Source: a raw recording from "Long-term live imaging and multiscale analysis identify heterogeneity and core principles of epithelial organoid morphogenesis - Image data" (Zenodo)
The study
The authors seeded cell clusters of patient-derived human cholangiocarcinoma (bile duct cancer) organoids, and of adult mouse pancreas organoids, in matrix gel inside FEP-foil cuvettes. They filmed them by light-sheet microscopy for up to 7 days, with temperature and CO2 control, to describe how cells, single organoids and whole cultures behave.

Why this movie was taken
It is one of many recordings made to sample organoid behaviour; no treatments were compared. These are untreated human cells. Green is LifeAct-mCherry (F-actin), magenta is H2B-eGFP (nuclei, chromatin); overlap looks white. It is a region and time window cropped by the authors, shown as a maximum-intensity z-projection, so near and far walls and neighbouring objects overlap and depth is lost. 144 frames, 30 min apart (interval from the paper), 0 to 71.5 h from the first frame; time since seeding is unknown. Scale 0.33 µm per pixel as shown, field about 183 µm wide. Contrast is fixed per channel; no drift correction. Abrupt whole-field shifts at 18.5, 47 and 68.5 h are inferred to be sample-holder movement. Medium was exchanged about every 48 h, at unknown times.

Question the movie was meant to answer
How do the cells and the objects they form change, if at all, in number, size, shape, position and internal organisation over about three days?

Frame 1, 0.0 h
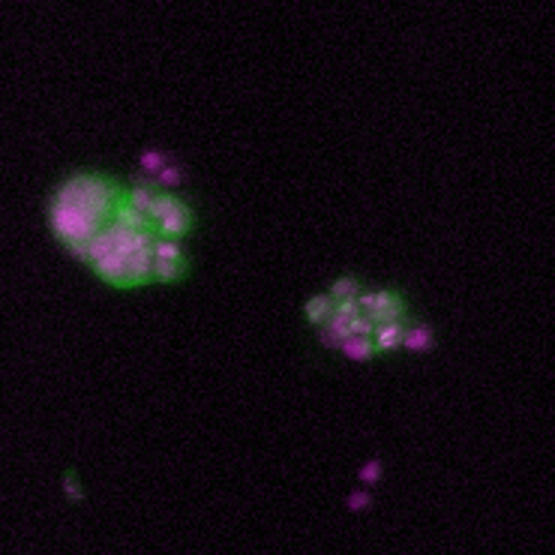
These are bile duct cancer cells regrowing as organoids from small clusters in matrix gel. Cholangiocyte-derived cells normally adhere through cadherin junctions, anchor to matrix through integrins, and polarise so that their apical surfaces can enclose a fluid-filled lumen. Division adds cells, actomyosin shapes the cortex, and dying cells are shed. LifeAct reports the F-actin cortex and contacts, and H2B reports chromatin, so the recording can test whether these clusters grow, hollow out, move, merge or die.

Two clusters now differ in organisation. The larger, about 45 µm across, is a cohesive group: F-actin outlines its margin and concentrates where cells meet, around broad, diffuse H2B areas that probably represent large or overlapping nuclei. Its smaller lobes may be small cells or blebs. No lumen is evident, though projection could hide one. The second cluster, roughly 35 µm across, has weaker, patchy F-actin and many small, unequal chromatin bodies, suggesting that some of its cells are dying or fragmented. One pair of bright parallel bars within it could be an anaphase, but a single frame cannot exclude broken chromatin. The isolated compact H2B bodies without detectable F-actin are probably dead cells or their remnants. Whether the second cluster still holds viable cells is the open question.

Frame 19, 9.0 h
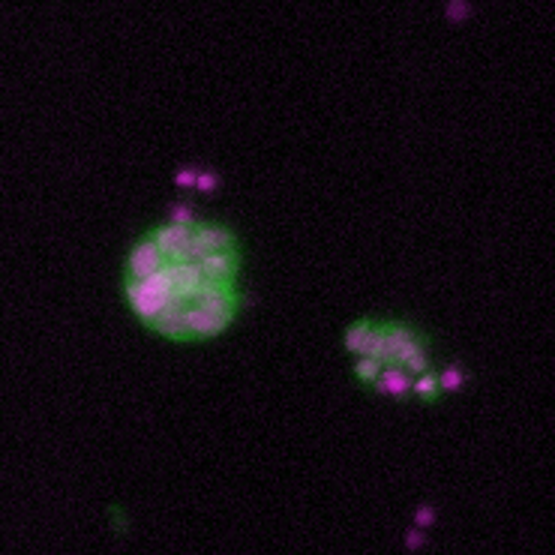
The larger cluster is compacting into an organoid: its lobes merge within about 3 h into a near-sphere under a continuous F-actin rim, roughly 38 to 40 µm across by 9 h. A last bulging cell is drawn in only between 7.5 and 8.5 h. This looks like cadherin adhesion and cortical actomyosin tension minimising exposed surface, though neither is labelled. Rearrangement alone could explain it, since the cluster is no larger and no division can be identified.

From about 6 to 8 h its nuclei lie mostly peripherally around a dimmer centre, perhaps an early lumen. Between 8 and 8.5 h that pattern is lost and the organoid narrows by about 6 to 7%. A small cavity may have emptied, though drawing in the bulge or a turn of the cluster would also reduce the outline, so a stable cavity is unproven. At least eight nuclei now resolve, supporting overlapping nuclei in the earlier broad H2B areas.

The second cluster gains a clearer F-actin outline around several nuclei, so it probably retains living cells, with compact, probably dead bodies kept at one edge. Its paired bars became one persistent bright body, arguing against anaphase. Shared displacement of clusters and debris is mostly sample drift, not migration.

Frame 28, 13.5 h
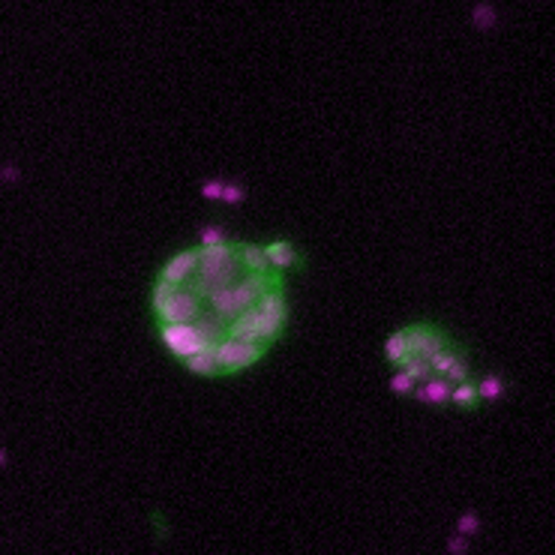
The larger organoid is probably inflating around a lumen, strengthening the earlier hint of one. It widens from about 38 to 44 µm, mostly after 11 h. If roughly spherical, that is about half again the volume within a few hours, too fast for cell growth alone. Its interior dims as nuclei take up the periphery, some flattened along the F-actin rim; nuclei over the dim centre may belong to the near or far wall. A short central F-actin streak at 10 to 11 h could be an apical seam where the cavity opened, though polarity is unlabelled. In other cholangiocyte organoids, ion transport draws water into the lumen, a likely driver here.

By 12 h a nucleated cell protrudes from the rim, then rounds up but stays attached; extrusion or failed integration would both fit. The brightest nucleus elongates against the wall without visibly dividing.

The second cluster does not enlarge. Its F-actin-rimmed side rounds while compact chromatin bodies line the opposite edge, now including another, suggesting that dying cells are sorted outward.

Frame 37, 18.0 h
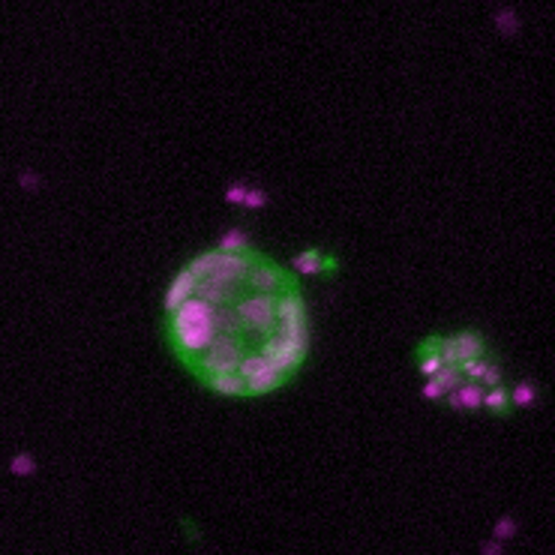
The larger organoid keeps inflating, but more slowly: it widens from about 44 to 48 µm, roughly a third more volume if spherical. Nuclei stay spread along the rim around a dim interior, which fits continued fluid filling of a lumen, though added cell mass may now contribute. At 14 h one chromatin body in the wall is a short, very bright bar, gone by 15 h. This is the best candidate so far for a metaphase plate, but no daughters can be traced. A nucleated bulge at 16 h is drawn back within an hour.

By 18 h the brightest nucleus and its neighbours have shifted together along the wall while outside debris keeps its arrangement, perhaps the start of collective rotation.

The protruding cell is almost detached, its chromatin smaller and uneven beside an F-actin clump, favouring extrusion and probably death.

The second cluster's smooth F-actin edge becomes lumpy and an edge nucleus condenses, weakening the idea that its living side was organising.

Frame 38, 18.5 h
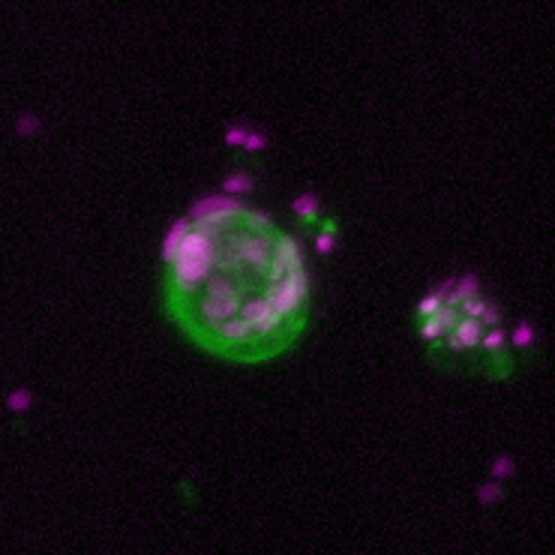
The organoid has probably changed little in this half hour. Its nuclei seem to spill past the F-actin rim on one side and leave a nucleus-free actin crescent on the other, but this is not cell extrusion or polarisation: the holder moved between the two channels, so H2B is offset from LifeAct by roughly 8 µm. The second cluster and outside debris show the same offset in the same direction. Allowing for that, the F-actin outline is still about 48 to 50 µm across, with nuclei in the wall around a dim interior, so the lumen has neither burst nor collapsed. The brightest nucleus moves almost with the debris, so this frame adds no support for rotation.

The extruding cell is the possible exception. Its two F-actin clumps keep their arrangement, but a second compact chromatin body appears near them. Fragmentation of a dying nucleus would fit, as would debris brought into view by the jolt.

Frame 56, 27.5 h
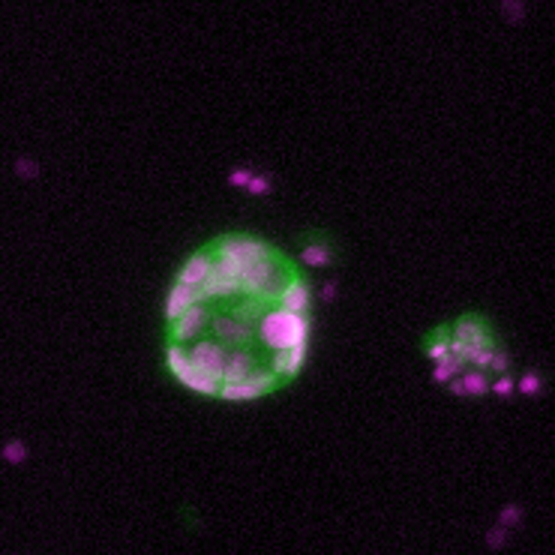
The organoid wall is now rotating as a cohesive sheet, reviving the idea raised at 18 h. The brightest nucleus crosses the organoid's face from one side at 20 h to the opposite rim by 26 h, about 5 µm/h in projection, while nearby debris holds its arrangement. Nuclei around most of the rim shift together, counterclockwise in this view and by very roughly 30° from 21 to 27 h, so a single migrating cell fits poorly and the rotation axis is probably oblique. In other epithelial spheres, integrin traction on matrix drives such rotation.

A wall cell also divides, with its stages in order. At 22.5 h a rim cell carries one compact, very bright chromatin bar lying across the wall, fitting a metaphase plate. By 23 h two compact bodies sit about 10 µm apart along the rim with F-actin between them, and from 23.5 to 24.5 h they are two dimmer, rounder neighbouring nuclei. The daughters therefore separated within the plane of the wall, which enlarges the sheet without adding a layer.

Enlargement has slowed: width reaches roughly 51 µm, then the organoid lengthens to about 46 × 55 µm with flattened sides and little net volume gain. An internal F-actin arc now bounds a cap of nuclei beside the dim interior, perhaps an apical border.

The extruded cell's bright F-actin clumps fade after 21.5 h around compact chromatin, supporting death. The second cluster does not grow.

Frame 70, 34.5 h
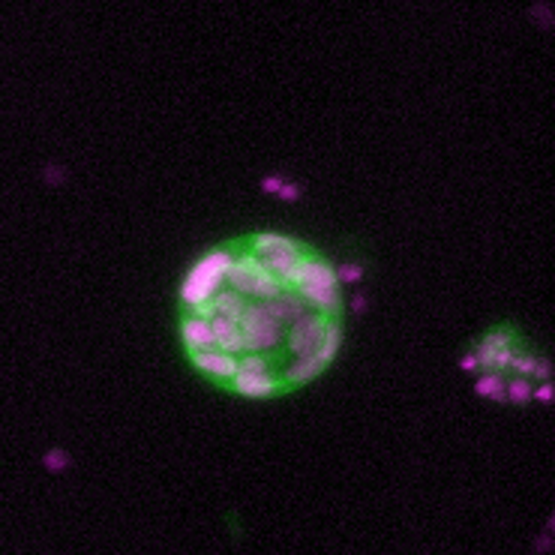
The organoid wall turns, pauses and then begins to turn back. The brightest nucleus leaves one rim after 27.5 h, lies mid-face at 30 h and reaches the opposite rim by 32 h, about 7 µm/h relative to the organoid. Rim nuclei mostly keep their earlier counterclockwise sense until about 31 h, so this return crossing probably runs along the other face, as continued rotation predicts. The F-actin-bounded cap of nuclei also changes side by 31 h. After a near-stop at about 32 h, rim nuclei shift clockwise together: the wall reverses, or its axis tips over. Matrix traction is the probable drive.

Division continues. At 32.5 h two short, very bright chromatin bars about 10 µm apart lie beside a dense F-actin patch and the brightest nucleus, and are gone by 33 h, fitting an anaphase. At 33.5 h another pair, parallel and about 10 µm apart, is the clearest anaphase of this interval. It is gone by 34 h, consistent with decondensation, but the daughters cannot be singled out.

The organoid rounds from 46 × 55 to about 54 µm across, suggesting renewed lumen pressure and perhaps added cells; its depth is unknown. The extruded cell's remaining F-actin nearly vanishes, and the second cluster does not grow while its F-actin weakens, both favouring decline.

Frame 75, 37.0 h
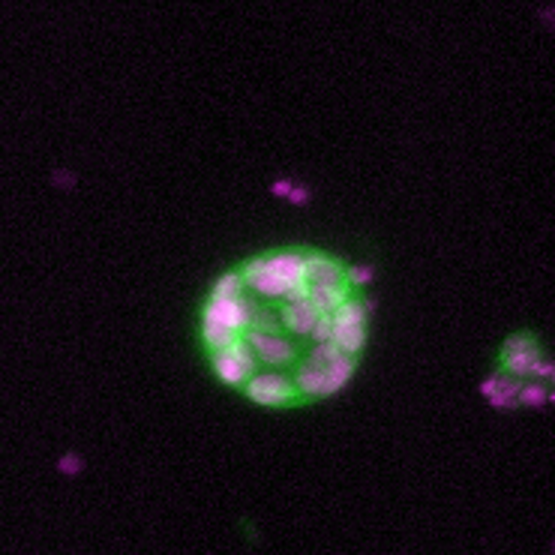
The organoid wall keeps turning clockwise in this view, opposite to its sense before 31 h, and the motion is clearly collective because several cells can be followed. The brightest nucleus travels about 16 µm along the rim in 2.5 h (roughly 6 µm/h), and nuclei in every sector of the rim advance in the same sense, most of them by 20 to 40°, while outside debris keeps its arrangement. A single migrating cell fits poorly. A true reversal of the sheet or a rotation axis that tipped through the image plane would both change the visible sense; unequal nuclear speeds could reflect such a tilt or cells sliding past each other.

The organoid also moves about 4 to 5 µm relative to debris, perhaps through uneven matrix traction, but stays near 54 µm across, with no clear net inflation. A round F-actin ring, about 11 µm wide, appears over the interior by 36.5 h: perhaps a rounded cell or small cavity, without condensed chromatin to indicate mitosis.

The second cluster regains a smooth F-actin rim around nuclei on one side, so the earlier view of steady decline was too simple.

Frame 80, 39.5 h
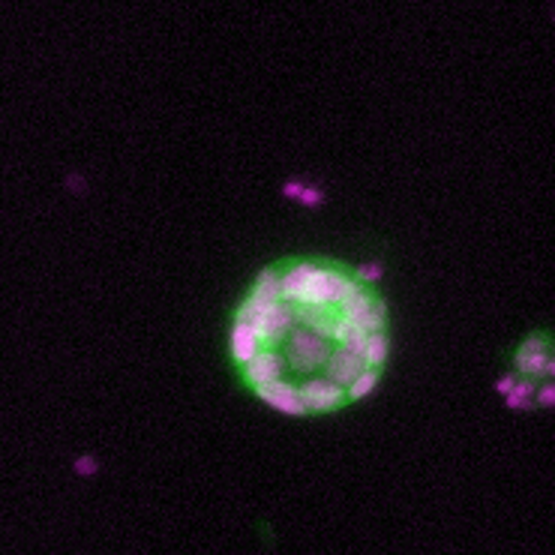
The organoid wall stops and reverses again. Its clockwise turn dies away by about 37.5 h, and from 38 h nuclei around most of the rim begin to move counterclockwise in this view, by roughly 10° by 39.5 h, though one side lags. A change in the sense of collective crawling or another tilt of the axis would both fit. The organoid also moves about 5 µm relative to debris, perhaps through uneven matrix traction. The attached chromatin remnant does not circulate with the wall, so it is probably held in matrix.

The organoid begins to shrink, from about 54 to 51 µm across, perhaps 10 to 15% of its volume if spherical. Loss of luminal fluid or actomyosin contraction would fit, as would a non-spherical body turning a narrower side to view.

The broad bright patch on the rim resolves into two nuclei by 38 h without condensed plates, favouring overlap over division. The earlier F-actin ring encloses a dim nucleus by 38 h, so it was probably a cell in the near or far wall, not a cavity.

By 39.5 h inner F-actin arcs separate peripheral nuclei from a dim centre, consistent with apical borders around a lumen. The second cluster does not grow.

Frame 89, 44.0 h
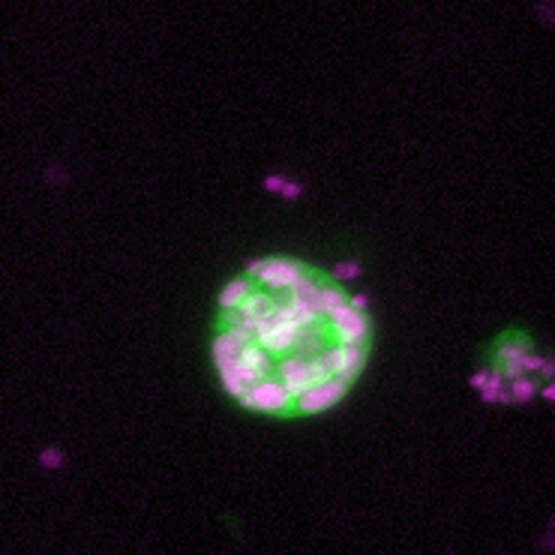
The organoid is now best read as a hollow, eccentric epithelium that has partly deflated. It narrows from about 51 µm to 48 to 49 µm at 40.5 to 42.5 h, then only partly recovers to about 50 µm (53 × 48) by 44 h. Its F-actin and H2B look denser while it is small, as expected if the wall thickens when luminal fluid is lost; turning of a non-spherical body could contribute. From 41 h an inner F-actin contour encloses a dim space roughly 32 × 25 µm in projection, probably the apical border of a lumen, while cells crowd more thickly at the opposite pole. Nuclei over the space may belong to near or far walls.

The wall keeps turning counterclockwise in this view, by very roughly 50° overall and fastest between 39.5 and 42 h, with every sector of the rim taking part. A bright nucleus on one side moves to the lower pole. The brightest nucleus, which had been at the thick pole, slides onto the organoid's face, so the axis is probably oblique.

At the thick pole an F-actin ring surrounds a nucleus at 41 h, but by 44 h a smaller ring, about 9 µm wide, encloses little chromatin. A second small lumen, a vacuole or a rounded cell would all fit. At 40 h a nucleus low in the wall becomes two short bright streaks for one time point, a possible but unproven anaphase.

Compact chromatin bodies emerging at the rim stay fixed relative to debris, so they were probably uncovered, not newly extruded. The second cluster keeps an F-actin-rich dome beside its compact bodies.

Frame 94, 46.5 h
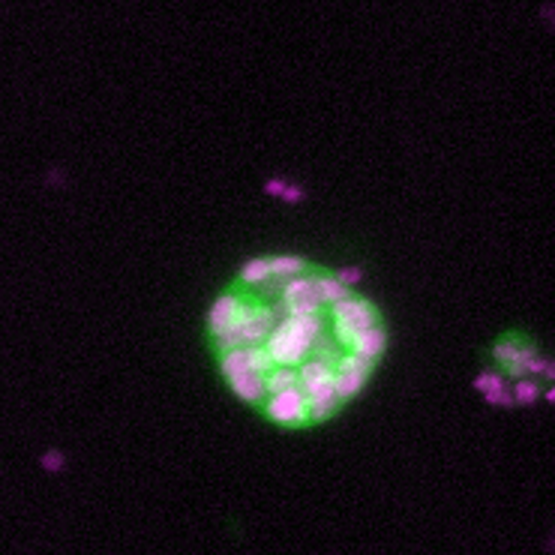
The organoid wall adds cells by division, again with traceable daughters. At 44.5 h a cell at the thick pole carries two short, parallel, very bright chromatin bars about 10 µm apart, fitting late anaphase. By 45 h they have become two rounder, dimmer nuclei, which stay neighbours through 46.5 h. The bars lie about 5 µm deeper than these daughters, as expected if the cell divided near its apical side and its nuclei moved back toward the base. Bright bodies elsewhere in the wall at 44.5 and 45.5 h may be further mitoses.

The organoid also refills, widening by about 6 to 7%, or roughly a fifth to a quarter more volume if its depth follows, and so regains about the size it had at 36 h. Division alone adds no volume, so renewed lumen filling is likely. A second dim space about 13 µm wide, bordered by an F-actin arc, opens near the former small ring, favouring a second cavity.

Rotation keeps its sense but is slower and uneven: lower-pole nuclei advance about 3–4 µm/h, while the daughters barely shift. The expanding wall covers one compact remnant. The second cluster does not grow.

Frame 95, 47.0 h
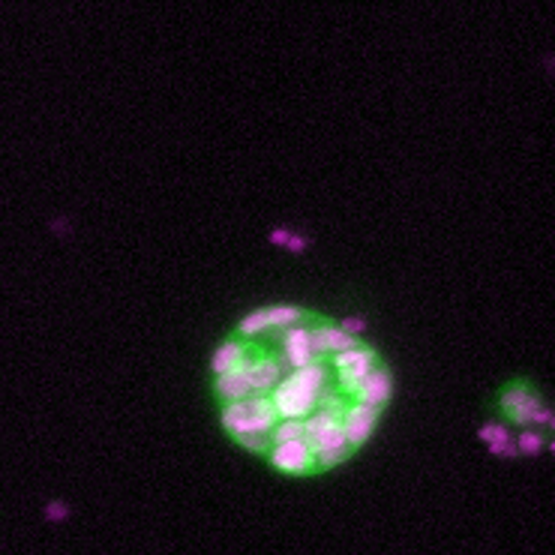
The organoid keeps its size and hollow architecture while one or two wall cells may be entering mitosis. It remains about 58 µm across, and the F-actin-bordered dim space survives, so neither lumen filling nor collapse is evident. The organoid, second cluster and debris all move roughly 17 µm together, which reflects holder movement, not migration.

Beside the upper cavity, a broad, diffuse H2B area becomes a brighter, sharper rod about 5 × 11 µm. Chromatin condensing into a metaphase plate seen edge-on would fit, but so would a nucleus turned on edge or overlapping nuclei separating. A narrower bar in the left wall lies against dimmer chromatin and is weaker evidence. Other nuclei also sharpen, so altered focus may contribute; separated daughters would settle it.

A polygonal F-actin ring about 7 µm wide now stands out near the small cavity, possibly a constricted apical surface or tiny lumen. Nuclei shift only 2–3 µm in inconsistent directions, giving no new support for rotation. The second cluster is unchanged.

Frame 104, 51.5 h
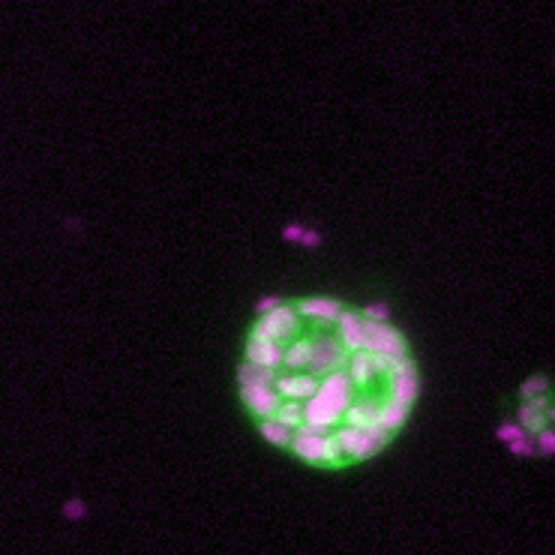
The organoid is adding cells by division while barely growing at first: its size holds, or dips slightly at 48 to 49 h, then rises by about 2 to 3 µm from 49.5 to 51.5 h. A bright, irregular chromatin mass low in the wall at 48 h is replaced at 48.5 h by two roughly parallel bars about 10 µm apart, then by rounder, dimmer nuclei, which fits a plate, anaphase and mitotic exit. The bright nucleus at the lower pole becomes coarsely speckled at 47.5 h, rounds up very bright inside an F-actin ring at 48 h, then dims, probably another mitosis passing from prophase to rounding. The F-actin patch beside it could be a daughter contact, but its daughters are not traceable. The rod noted at 47 h is gone by 48 h without identifiable daughters.

The two dim spaces persist, the one on the right becoming a clearer F-actin-lined pocket about 15 µm wide, favouring separate lumina. The brightest nucleus shifts only about 5 µm within the organoid, and rim nuclei show almost no net turn, so rotation has nearly paused.

A compact remnant uncovered at the rim by 48 h stays fixed relative to debris, arguing against fresh extrusion. The second cluster's F-actin dome weakens by 51.5 h, through decline or turning.

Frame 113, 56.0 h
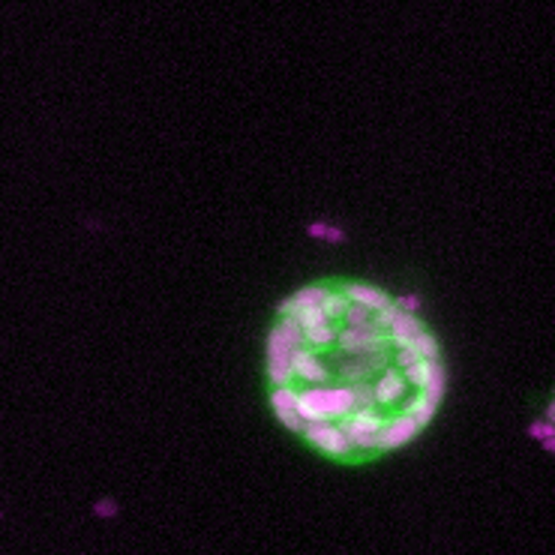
The organoid wall resumes a slow, coherent turn after the near-pause, now clockwise in this view and so opposite to its sense before the pause, while its internal cavities become more sharply bounded. The brightest nucleus shifts about 11 µm within the organoid and swings its long axis from oblique to nearly flat along the lower wall. The nucleus beside it, a top rim nucleus and the right-hand pocket all advance in the same sense, by very roughly 15 to 20°, so collective motion fits better than one migrating cell.

From 53 h, bright inner F-actin arcs extend along the right and lower walls. By 56 h they nearly surround the central dim space and the pocket together, probably as apical borders. The two may therefore connect in depth, which weakens the case for separate lumina. The nucleus now over the pocket could lie in a near or far wall, or in a cell bulging inward.

The organoid lengthens to about 58 × 62 µm, a modest change, and its advancing edge covers one compact remnant by 53 h. A nucleus near the upper wall becomes a bright rod at 52.5 h, but it broadens again by 53 h without separating daughters, so a plate is possible and a nucleus turned on edge at least as likely. The second cluster has drifted largely out of view, so its state cannot be judged.

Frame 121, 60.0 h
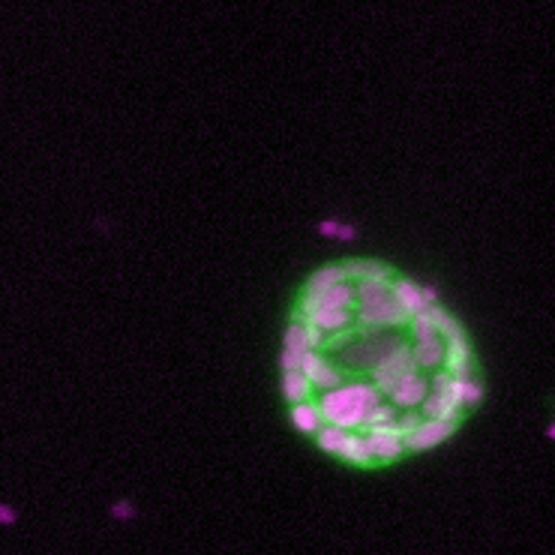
The organoid is inflating again: it widens from about 58 × 62 to 67 × 70 µm in 4 h, perhaps 40% more volume if depth follows. That is fast for cell growth, and no division is clear, so fluid secretion into the lumen is the likely driver. Expansion is uneven. Relative to debris, the right side advances about 10 µm and the top 6 µm, while the opposite edges hold, suggesting a more compliant wall or weaker matrix there. The attached remnant is displaced outward as the wall expands.

From about 58 h, a second inner F-actin arc follows the top wall, leaving a rim layer of nuclei outside these probable apical borders. The dim centre is now lens-shaped where two contours cross, so it may be the overlap of two lumens, or one lobed lumen, rather than a whole cavity.

The nuclei largely keep their arrangement, so rotation has nearly stopped again. The brightest nucleus broadens, probably by turning face-on. At 60 h, bright chromatin sits in a sudden corner of the wall; mitosis, a bulging cell or adhering debris would fit.

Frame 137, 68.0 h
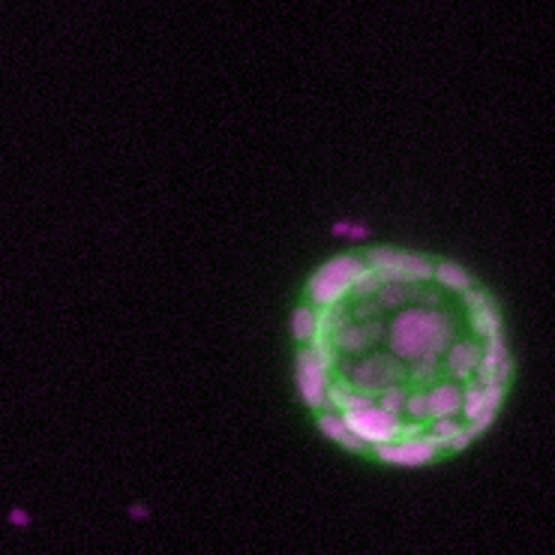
The organoid is opening into one large lumen, probably because its compartments coalesce. Two F-actin contours still cross at 64 h. Then the upper arc flattens toward the top wall by 66.5 h and the lower one fades by 68 h, leaving a near-circular inner contour about 57 µm wide. Pressure may have retracted a septum whose cells joined the wall: a nucleus about 10 × 18 µm beside the partition broadens to a round, 17 µm profile, as if turned face-on. A partition merely tilting face-on would also lose its edge, so fusion is not proven.

Cells divide during this reshaping. At 65 h a round nucleus in the left wall has become a bright bar about 11 µm long, fitting a metaphase plate; by 65.5 h two nuclei lie on either side of its place, along the axis expected for a spindle. At 67 h a sharper, very bright plate stands beside the brightest nucleus, and by 67.5 h two small nuclei flank it, probably its daughters.

Outer size rises from 67 × 70 to about 73 to 75 µm, roughly 30% more volume if spherical, again mainly at the top and right. Most of this comes by 63.5 h, followed by a plateau, so fluid filling probably slows; stretched, flattened rim nuclei fit that.

The 60 h corner smooths within 1.5 h without identifiable daughters, favouring a displaced remnant or a withdrawn bulge over mitosis. The brightest nucleus stays on the lower wall, so rotation remains minimal.

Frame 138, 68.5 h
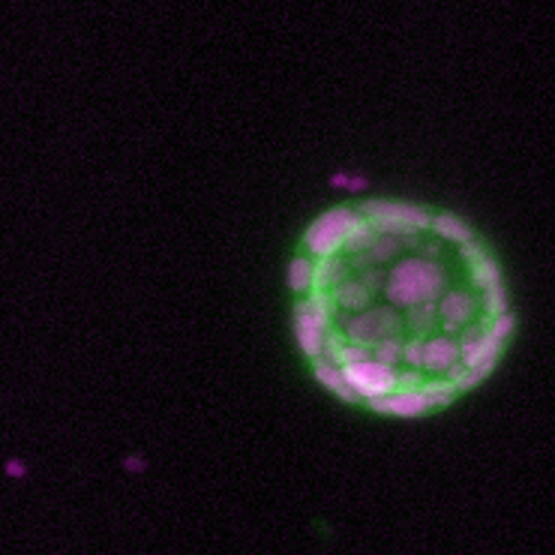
The organoid holds its size and single-lumen form: it stays about 73 µm across, its dim interior persists, and nuclei still line the F-actin rim, so it neither bursts nor collapses. It moves about 16 µm together with the outside remnants, so the displacement is holder movement rather than migration.

The wall may be completing the retraction suggested at 68 h. A short, oblique F-actin strand inside the lower contour is no longer separate, and the inner border there now forms one smoother arc. A partition being absorbed into the apical surface would fit, but a small tilt from the jolt could superimpose the two edges equally well.

Once the shared shift is allowed for, the brightest nucleus and the broad, round one keep their places to within about 2 µm, so rotation remains minimal. A nucleus on the right rim now appears more compact, at a slight corner. With no chromatin plate or daughters, a changed viewing angle or a slight bulge is likelier than mitosis.

